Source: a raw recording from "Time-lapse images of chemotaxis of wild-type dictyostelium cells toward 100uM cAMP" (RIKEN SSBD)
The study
Micropipette chemotaxis assays on Dictyostelium discoideum (AX2 background), testing the role of Gip1, a protein that binds heterotrimeric G proteins. Cells were starved for 1 h, given cAMP pulses for 4 h and seeded on a glass-bottom dish.

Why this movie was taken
It films gip1 knockout cells expressing Gip1(N)-GFPF, the N-terminal PH domain (amino acids 1-109) tagged with GFP-Flag; the other recording is of the knockout alone. The pipette enters from the right, tip near the centre, and releases 100 µM cAMP at constant pressure (10 hPa). It is in place from the first frame; the exact start of release is not recorded. There is one greyscale transmitted-light channel; neither GFP nor the gradient, highest at the tip, is visible. 2.5 µm per pixel; 300 frames, 30 s apart (every third source frame), 0 to 149.5 min. Uneven, drifting illumination and brightness drops at about 41, 64 and 94.5 min are probably imaging effects.

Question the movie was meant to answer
How do knockout cells carrying only this Gip1 fragment move and distribute themselves around a strong cAMP source over time?

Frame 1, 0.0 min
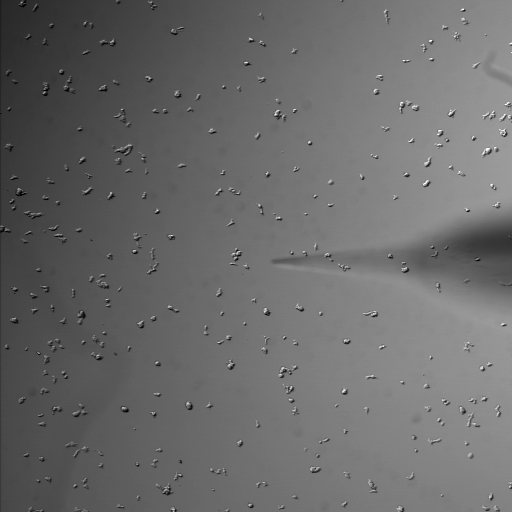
These are starved *Dictyostelium* amoebae, each able to read a cAMP gradient and crawl up it. In this species, cAMP binds the receptor cAR1, which activates the heterotrimeric G protein Gα2βγ. Gβγ and Gα2 then drive Ras, PI3K and other pathways that build actin at the front, while myosin II contracts the rear. Five hours of starvation and pulsing normally induces this machinery. Other work shows that Gip1 holds a pool of G proteins in the cytosol and feeds them to the membrane under stimulation, extending sensing to high cAMP, where receptors near the source approach saturation. G-protein binding has been assigned to the C-terminal region, so the PH domain alone probably cannot restore that range; this movie tests that.

At this moment the population shows no collective response. Cells lie scattered as singles and small clusters, with no ring or mound at the pipette tip and no streams leading to it. Rounded cells sit among elongated and branched ones, so many are polarised or extending pseudopods, but their long axes share no evident direction. The small clusters probably reflect seeding or cell–cell adhesion acquired in development. One frame cannot show motility, or whether a gradient has already formed.

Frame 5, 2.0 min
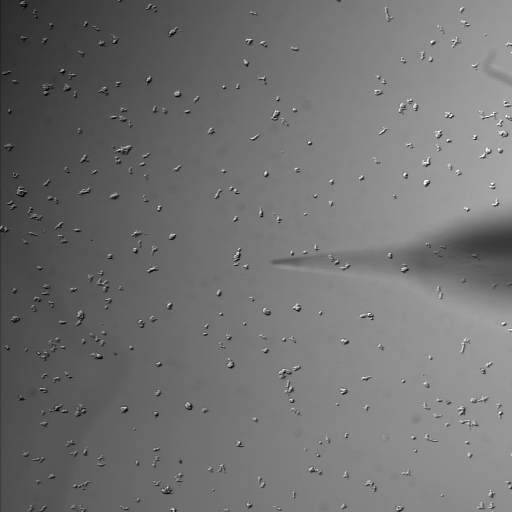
The cells are alive and motile, and in these first two minutes they drift slightly toward the pipette. Roughly two thirds end nearer the tip, at a mean inward rate of about 0.9 µm/min. The bias comes from all sides and is absent among cells that barely move, so it is not a shift of the whole field. The first dilute cAMP spreading from the pipette has probably reached them, giving the cAR1–G protein pathway a gradient it can still read, although neither the gradient nor the start of release is visible.

Meanwhile many amoebae swap one protrusion for another: elongated cells shorten, compact ones stretch or branch, and touching cells separate or regroup, as in the chain beside the pipette shaft. Such turnover means actin is assembling and retracting within tens of seconds.

Most displacements are less than a cell length. The small group just ahead of the tip draws into a tighter column without advancing on it, and several small rounded cells close to the tip hardly move. Those could be saturated by cAMP, poorly developed or unhealthy; they were already round at the start. The interval is too short for accumulation, so it says nothing yet about whether the fragment rescues.

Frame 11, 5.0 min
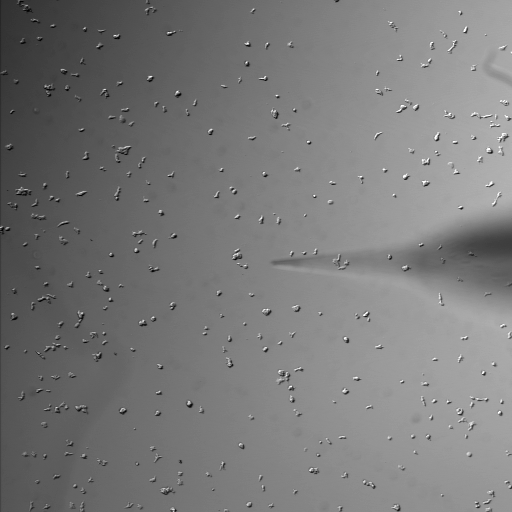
The slight inward drift of the first minutes is fading. Between 2 and 4 min the cells still gain about 0.5 µm/min toward the tip, but from about 4 min the bias can no longer be told from random movement. cAMP building up around the cells could be pushing receptors toward saturation and erasing a usable front–back difference, or the first response may simply have adapted.

Motility itself continues. Loose groups change partners: an elongated pair below the pipette separates into two cells, small cells detach from a clump nearer the tip, and the column just ahead of the tip compacts without advancing. Adhesion therefore does not lock these cells together. They are slow, however: half move less than about 6 µm in three minutes, though a few cover tens of micrometres.

Many cells within a few hundred micrometres of the tip are compact and barely move, including the round ones beside it, whereas elongated, branched cells are commoner farther out. Near-saturated receptors close to the source could produce that contrast, but so could uneven cell health or development, and it was partly present at the start. Whether the PH-domain fragment restores sensing remains open.

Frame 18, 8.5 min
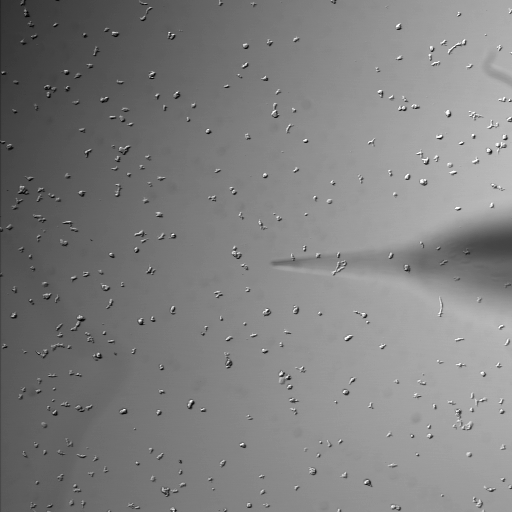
Neighbouring cells are lining up end to end, while the early inward bias is gone and the population makes no further net approach to the source. The branched group beside the pipette shaft draws into a narrow, slanted file. Farther back, an elongated body lengthens away from the shaft from about 35 to 50 µm, long for a single amoeba, so it is probably two cells joined head to tail. Similar short chains persist far from the tip. Developed *Dictyostelium* cells adhere this way and can follow cAMP released from a neighbour's rear, so local signalling is possible, though adhesion alone could also produce these files.

Cells closest to the tip mostly hold position: the column ahead of it shifts only slightly, and the compact cells below barely move. Some rounded cells do change, including one below the shaft that elongates, so compactness is not always a fixed, unhealthy state. Across the field the cells net only about 6 µm in 3.5 min, with inward and outward moves balanced. At this slow pace little accumulation could have built up, so the lost direction says more than the missing crowd.

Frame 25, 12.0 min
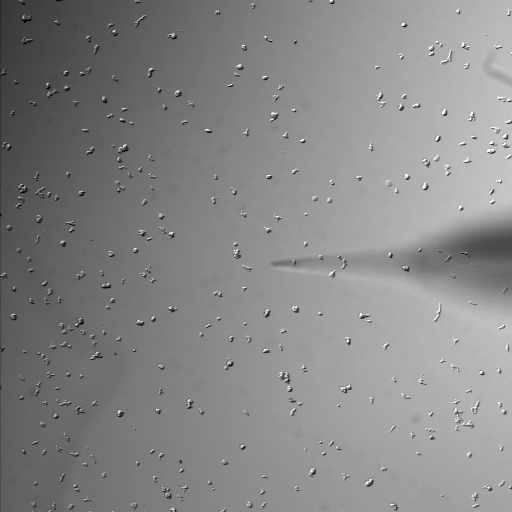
The cells keep making and breaking contacts and still show no shared movement toward the source. The slanted file beside the pipette shaft comes apart by about 11 min, leaving one cell below and others behind it, so that alignment was a brief adhesion rather than the start of a stream. The long body farther back stays extended and only bends and shifts slightly. Below the tip, loose neighbours instead pull into a compact clump, consistent with local contact or signalling between cells.

One cell above the shaft elongates, then rounds up and by 12 min is a pale, low-contrast disc, and two nearby round cells look similarly pale. They have probably lost polarity and may be swelling or dying, though rounding before division is possible for the first.

The column ahead of the tip rearranges without advancing. Continued protrusion elsewhere argues against a general motor failure, but weak sensing, incomplete development or late cAMP release could each explain the missing steering.

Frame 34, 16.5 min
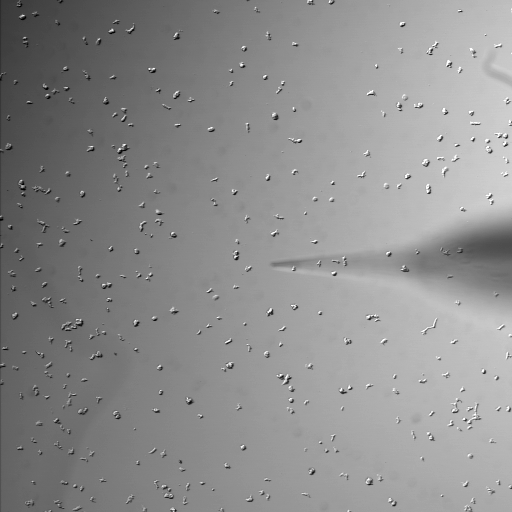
Cells are still exchanging partners locally without any net movement toward the source. Above the tip, an elongated cell crawls onto a round neighbour and by about 15 min sticks to it, a course not aimed at the pipette. The clump below the tip loosens again and extends arms, while a branched chain forms far behind it. The long body behind the shaft kinks and shifts by a few tens of micrometres, so it is motile. These moves fit random crawling plus adhesion, perhaps with weak cell-to-cell cAMP signalling.

The column ahead of the tip still does not advance, and a branched cell on the shaft rounds up within a minute, so some cells lose polarity here.

The three pale discs persist without cleaving, which makes division less likely for the first. Two more appear, one above the shaft at about 16 min and one just below and ahead of the tip. Swelling or death is plausible, but transmitted light cannot confirm it. Working motility increasingly points to missing directional information, though release timing remains unknown.

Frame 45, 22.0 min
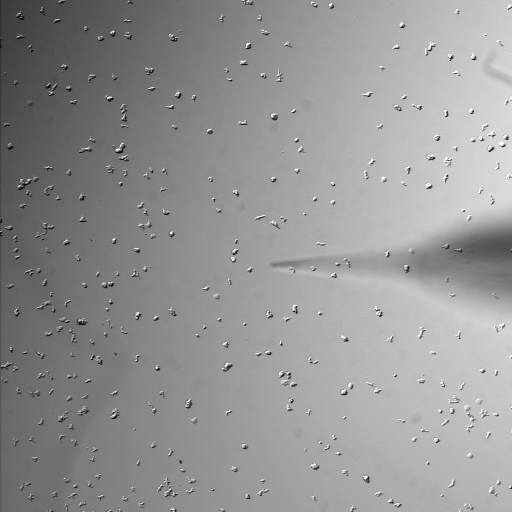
The amoebae still crawl and adhere without converging on the source. The elongated cell that stuck to a round neighbour above the tip slips free by about 20 min and moves below it. The branched chain far behind the shaft breaks up, a cell cluster far in front of the tip disperses, and the long body behind the shaft shortens to roughly 35 µm. These contacts therefore remain reversible, without maturing into streams.

Near the source, the column loosens slightly without advancing, while the clump below it retracts its arms into rounder cells. A few cells just above the tip shift by tens of micrometres, but one of them moves away.

Another cell, over the shaft, becomes a pale disc by about 21 min, and at least two appear in the broken chain. Because such discs also occur far from the tip, local cAMP saturation alone is unlikely to explain them; poor health or swelling is plausible. Weak gradient sensing remains consistent with the missing approach, but is not proven.

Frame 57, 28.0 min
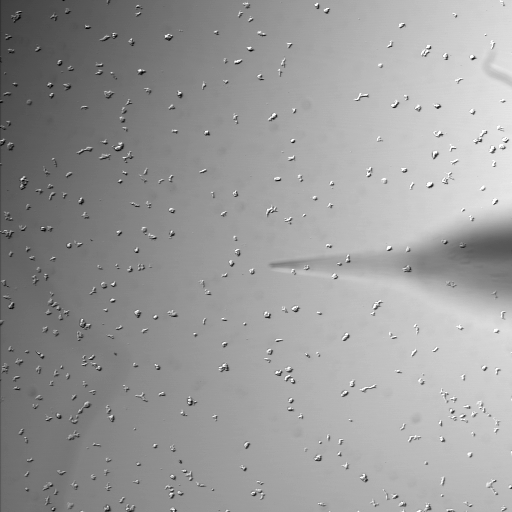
The amoebae still crawl, fork and adhere without steering toward the source. The few cells just ahead of the tip rearrange by roughly a cell length. An elongated cell above the tip joins a neighbour in a branched pair that ends no closer. Farther back above the shaft, an elongated body throws out a fork at about 26 min and drifts a few tens of micrometres, so pseudopods still form and compete.

Two files form above the shaft by about 25 min, the longer roughly 100 µm. One splits into shorter pieces, and the other collapses into a branched clump by 28 min. This is consistent with head-to-tail adhesion, perhaps aided by cell-released cAMP, that never matures into streams.

The pale disc just below and ahead of the tip and those in the far chain are no longer evident, and textured, crawling cells lie nearby. One over the shaft also regains contrast. Some pale cells were therefore probably only temporarily rounded or loosely attached, not dying as I suggested, although another above the shaft persists.

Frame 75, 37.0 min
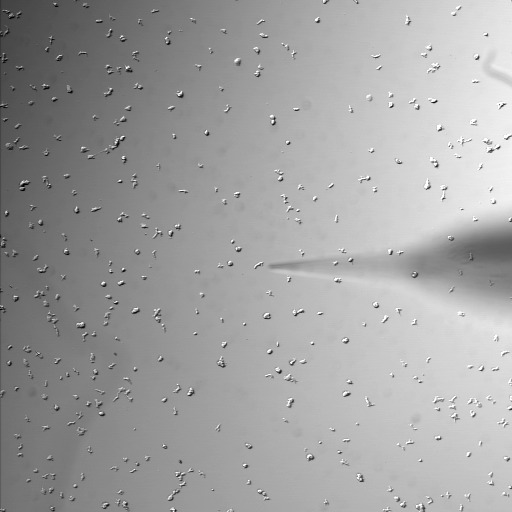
The amoebae still lack a collective response to the source, although one elongated cell now lies just in front of the tip and points at it. It is the cell that sat slightly below and ahead of the tip; in 9 min it moves steadily from about 45 to 25 µm from the opening. It may be sensing cAMP, but its neighbours in the column mostly exchange positions without following, so chance crawling fits equally well.

Above the shaft, an elongated body stretches until a thin tether joins two ends, then separates by about 35 min into a crawling cell and a pale disc. It was probably two adhering cells pulling apart, though cytokinesis is not excluded. The disc again follows a loss of polarity, and another appears far above the tip where an elongated cell had been.

Far ahead of the tip, several cells link into a broken file roughly 120 µm long that does not point at the pipette. Adhesion, perhaps with cell-to-cell cAMP relay, could organise it, so some local coordination may persist while long-range steering remains unproven.

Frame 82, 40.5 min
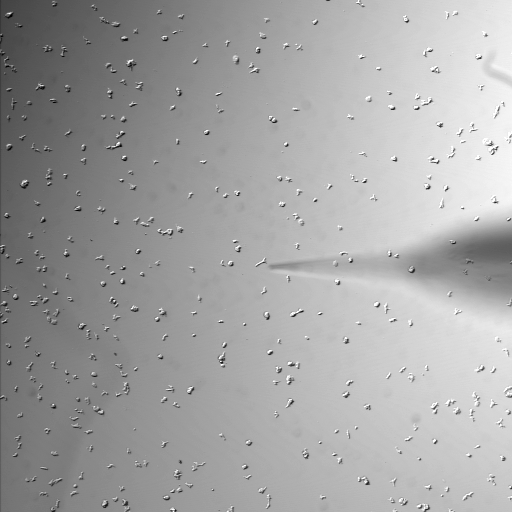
The amoebae keep pairing, stretching and separating, still without a shared turn toward the source. The cell in front of the tip lengthens and forks but gains no ground over 3.5 min, and the compact cells ahead of it barely shift. Its orientation therefore has not become a sustained approach, which favours chance crawling or very weak sensing over effective chemotaxis.

The broken file far ahead of the tip has scattered into separate cells and pairs, so any local coordination there was brief. Nearer the tip, other cells draw into a short, loose file without streaming inward. Above the shaft, an elongated cell joins two neighbours, while a stretched body thins at its middle and separates into a round cell and a crawling one. As before, parting of two adherent cells seems likelier than cytokinesis.

A cell over the shaft becomes a pale disc, and another broad, pale disc appears in a cluster far behind the tip, so loss of polarity or weak attachment still recurs at different distances from the source.

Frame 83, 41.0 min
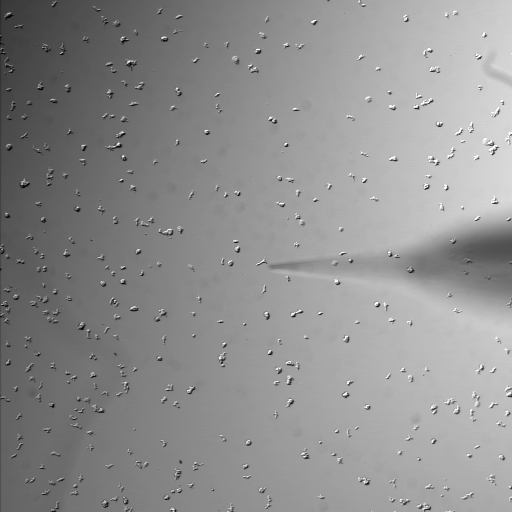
The amoebae made no collective move in these 30 s, which is long enough for a pseudopod to form or retract but allows only about 5 µm of crawling at typical speed. The cell in front of the tip shortens its fork slightly without gaining ground, and the compact cells ahead of it hold position. The loose file above and ahead of the tip keeps its order, while its members only reshape.

Elsewhere, single cells change independently: far ahead of the tip, a compact cell becomes wedge-shaped, another elongates, and two small neighbours draw closer together. Actin turnover therefore continues cell by cell. In this species a sudden cAMP rise can make cells round up together (the "cringe"), and no such synchronous rounding shows here. The slight dimming also covers cell-free areas, so it is an imaging effect rather than a relay wave. The interval is too short to bear on whether the fragment restores sensing.

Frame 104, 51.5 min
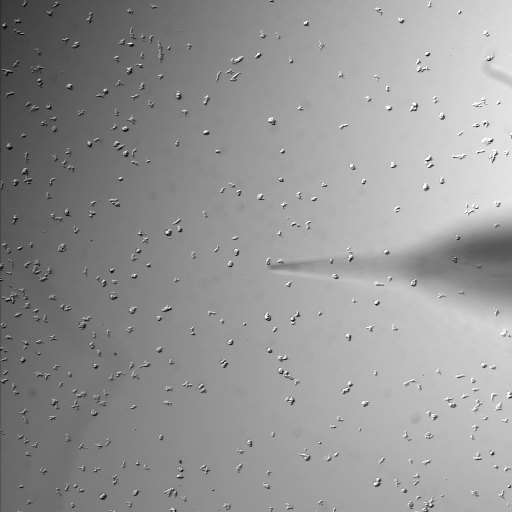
The amoebae still crawl and adhere without gathering, and one shows directly that the source does not hold a cell. A small cell comes in from about 60 µm below the tip, passes right under the opening at about 46.5–48.5 min and crawls on to the far side. Cells with working sensing at high cAMP should turn back toward the source, so this overshoot fits receptors too saturated there to give direction, or chance crawling. The forked cell seen earlier shortens, rounds up and edges about 20 µm to the tip, where it stays. The compact cells ahead of the tip hardly move.

Farther out, a faint inward drift appears, clearest in the cells above the tip at about 1 µm/min. The cells are slow, with typical net travel of only about 20 µm in 10.5 min, so little accumulation is yet possible.

Above the shaft, a loose file reassembles and then contracts into a tight clump by 50 min, showing adhesion without streaming. The isolated pale disc there stays put through 48 min, then regains texture and short protrusions by 50 min. This strengthens the case for reversible loss of polarity or attachment over death, although the broad pale body in the cluster farther back persists.

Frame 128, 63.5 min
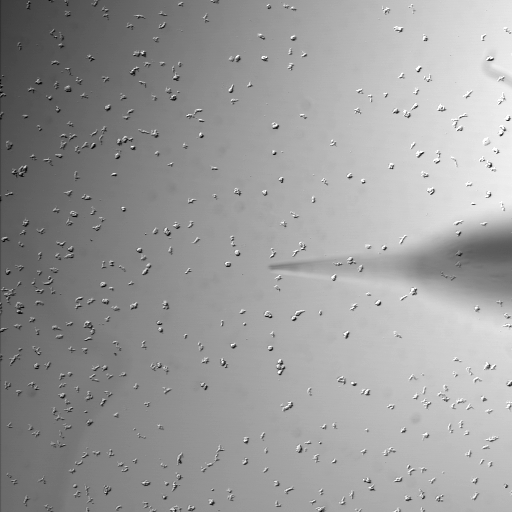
The outlying cells have begun to move toward the source together. About 70% end this interval nearer the tip, and cells beyond 450 µm gain nearly 2 µm/min on average; the bias comes from ahead, above, below and behind, which a simple flow could not give. Within 250 µm it almost vanishes. Guidance that works in dilute cAMP and fades near the source is what loss of Gip1 is reported to cause (PMC6219514). Why it appears only now is unclear: continued development, or degradation of cAMP by the cells' own phosphodiesterase, could contribute.

Near the tip, cells wander. The one that sat at the opening elongates and drifts about 30 µm away, and the small one beside it crosses under the shaft. Above, two neighbours join by about 55 min and end perhaps 35 µm nearer, and two behind them gain about 45 µm, at only 3–4 µm/min. The round cells ahead of and below the tip barely move, whether from saturation or poor condition.

Adhesion remains reversible: a file of roughly 90 µm above the shaft breaks up by 57.5 min, while one below the tip tightens into a clump. The broad pale body far behind the tip stays fixed as neighbours leave, so it may be damaged or only weakly attached.

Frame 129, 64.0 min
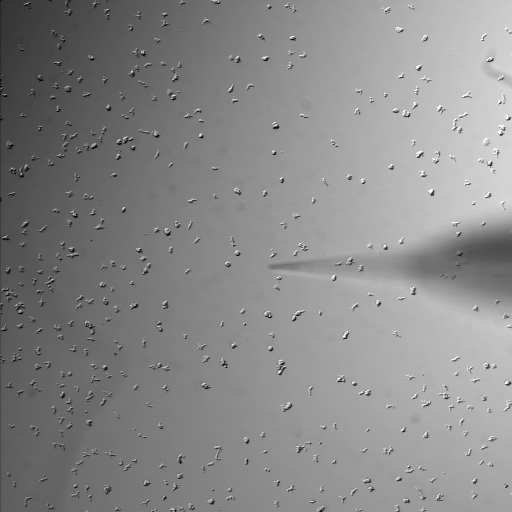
Even within these 30 s the inward migration shows: about two thirds of the cells shift toward the tip, by roughly 1 µm on average, from all sides and at the same rate as in the surrounding minutes. So slow a bias is invisible in any one cell, yet across hundreds it means that the gradient is being read at a distance.

Individual cells meanwhile keep remodelling. Above the shaft, one elongated cell shortens to about half its length and a thin, curved cell thickens. Below the shaft, a compact cell and its thin, elongated partner no longer visibly touch. Pseudopod retraction and loss of contact on this timescale fit continuing actin turnover and myosin-driven contraction.

The cells close above the tip change outline but gain no clear ground, as expected at a few micrometres per minute, and the compact cells ahead of and below it stay put. No synchronous rounding suggests a sudden shared cAMP rise; the dimming also affects cell-free areas, so it is an imaging effect. Whether the PH-domain fragment contributes to this sensing remains unresolved.

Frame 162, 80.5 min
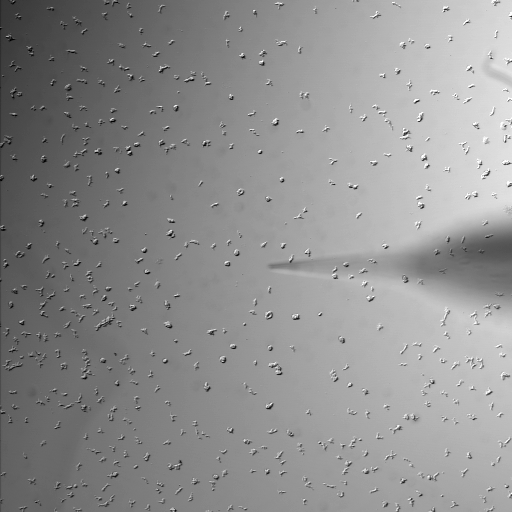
The inward migration strengthens far from the source while the cells around the tip stay unguided. Over 16.5 min about three quarters of the cells end nearer the tip. Those beyond 450 µm gain about 2.7 µm/min, those at 250–450 µm about 1.6, and those within 250 µm hardly anything. The field fills, with nearly a fifth more separate cells and clumps than at 64 min, mostly beyond 400 µm from the tip, so recruits are probably entering from outside. Convergence from all sides argues for cAMP sensing rather than flow.

Near the tip about five cells remain within 100 µm, much as before, but the innermost two drift from about 35 to 60 µm. Of the two that had been approaching from above, one reaches about 55 µm and the other stays near 150 µm. Cells thus reach this zone without collecting in it, as expected if high cAMP gives them no usable front–back difference.

Round bodies ahead of and below the tip stay fixed for 16 min; the largest, about 20 µm across, are probably small clumps. Above the shaft, two rounded neighbours creep into contact at only about 2–3 µm/min, and other cells draw into loose files and a clump, so local adhesion persists alongside the new guidance.

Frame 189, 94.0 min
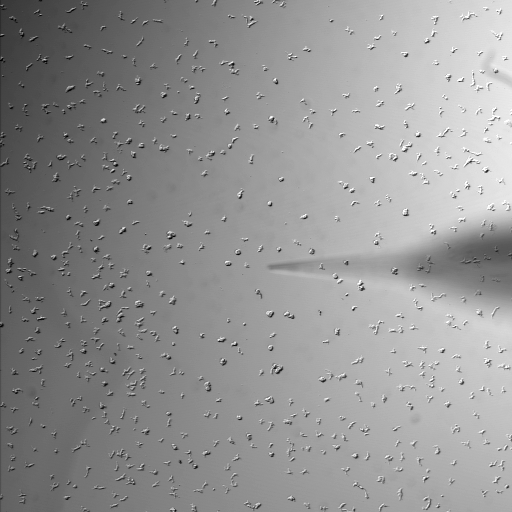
The population is converging on the source from every side, but the movement fades as cells come near. Nearly nine in ten followed cells end closer to the tip; those beyond 450 µm gain almost 4 µm/min, those at 250–450 µm about 3, and those within 250 µm less than 1. More cells enter the field, and density rises beyond about 300 µm while the zone around the tip hardly changes. Graded failure toward the source fits near-saturated receptors, although poor attachment or health could also hold the inner cells back.

One compact body above the tip barely moves, staying about 150 µm away. The two small cells just above the tip edge in by only about 10 µm. Most round bodies within a few hundred micrometres also stay put, while elongated and branched cells farther out keep moving.

Above the shaft, cells form a loose file of roughly 200 µm by 87 min, running along the pipette rather than toward its tip; it loosens and scatters by 94 min. The broad pale body far behind the tip regains texture and protrusions at about 87–88 min, after more than 40 min of pallor, so this state can be long yet reversible.

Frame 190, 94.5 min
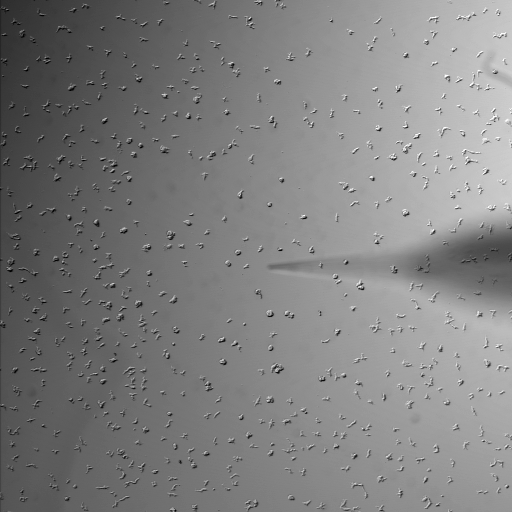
The shared inward migration is visible even in 30 s: nearly four in five cells shift toward the tip, by about 2 µm on average, from all sides. That is about twice the rate half an hour earlier, so the guided state is growing steadily.

Individual cells still reshape strongly. Above the shaft, a small, many-armed cell draws out into a thin rod almost in place, a nearby irregular cell lengthens into a crescent, and a long body farther back bends and forks. Such rapid reshaping fits local actin assembly and myosin-driven retraction, with competing pseudopods on which the gradient imposes only an average bias.

Most round bodies around the tip, and the large round one above the shaft, hardly change position or outline, so they are not visibly extending strong fronts. Saturated receptors or poor condition remain possible causes.

No synchronous rounding accompanies the dimming, which also covers cell-free areas and is therefore an imaging effect rather than a cAMP response. The interval adds nothing decisive about rescue by the PH domain.

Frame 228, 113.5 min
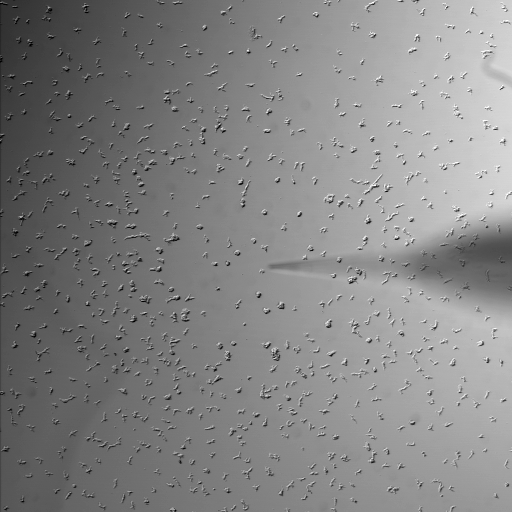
The inward march now moves most of the population. Followed cells gain about 70 µm toward the tip in 19 min, at close to 5 µm/min everywhere beyond 250 µm, and the cells have sped up as well as turned. The crowd gathers into a belt densest about 360 µm from the tip, around a sparse zone some 190 µm in radius. Convergence from several sides argues against bulk flow and favours cAMP sensing, although signals relayed between cells could contribute.

Inside the belt the march slows: cells within 250 µm gain only about 1.4 µm/min, several compact ones ahead of and above the tip barely move, and no cluster forms at the source. The large round body above the shaft, about 20 µm across and possibly a small clump, travels about 90 µm tipward, so a round outline need not mean immobility. Elsewhere, gip1 knockouts respond normally to dilute cAMP but fail at high concentrations (PMC6219514). This pattern fits that defect, with the PH domain not evidently restoring the upper range, though poor condition may also hold the inner cells back.

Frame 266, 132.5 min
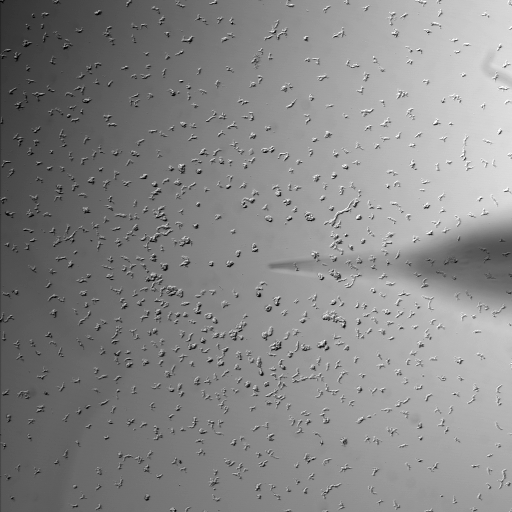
The inward migration continues, tightening the cells into a denser belt instead of a mound on the tip. Its crest advances to about 290 µm from the tip and its inner edge to about 140 µm. The outskirts below and ahead of the tip thin as cells move inward. Above the shaft, a head-to-tail chain crawls about 100 µm obliquely toward the tip, at roughly 5 µm/min, and grows from about 80 to 125 µm. It keeps pace with the single cells around it and persists throughout; local cAMP relay probably helps hold it together.

Inside the belt, the compact cells just ahead of and below the tip hardly move, and a clump over the shaft creeps only about 50 µm tipward. Crowding is turning into larger clumps below the tip and ahead of it, probably by adhesion. Cells beyond 250 µm gain about 5 µm/min toward the source, those at 125–225 µm only 2–3, and those closer almost nothing. Guidance that fades inward fits receptors near saturation without Gip1's G-protein reserve, which the PH domain seems not to restore, although crowding and poor health may also slow the inner cells.

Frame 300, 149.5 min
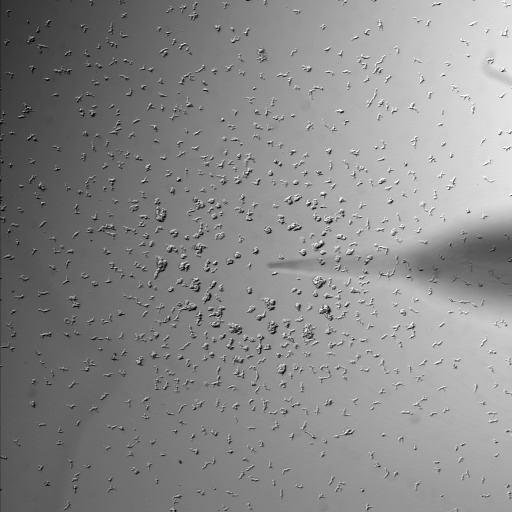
The inward-moving cells are condensing into compact multicellular clumps, and the belt has become a tightening, broken ring instead of one mound at the source. Its crest now lies about 200 µm from the tip and its inner edge within 100 µm, each some 50–90 µm closer than 17 min earlier, while its outskirts thin. Two loose groups, beside and below the shaft, draw together about 130 and 175 µm from the tip; the first is round by about 144 min and then holds almost still. The long chain above the shaft shortens by 138 min and has drawn into a clump by 141 min, so it too was transient. Adhesion in a crowd, probably helped by local cAMP relay, could build these clumps.

Cells beyond 250 µm still gain about 6 µm/min, but those within 250 µm only about 2. The compact cells just ahead of the tip barely move in 17 min, and only about ten cells or clumps lie within 125 µm, as at 94 min. Since cells that crawled in also slow down, poor health alone fits less well than failed sensing near the source, though clumping may brake them too. Gradient guidance appears to work at a distance and to fail at high cAMP, as expected if the PH domain does not rescue.

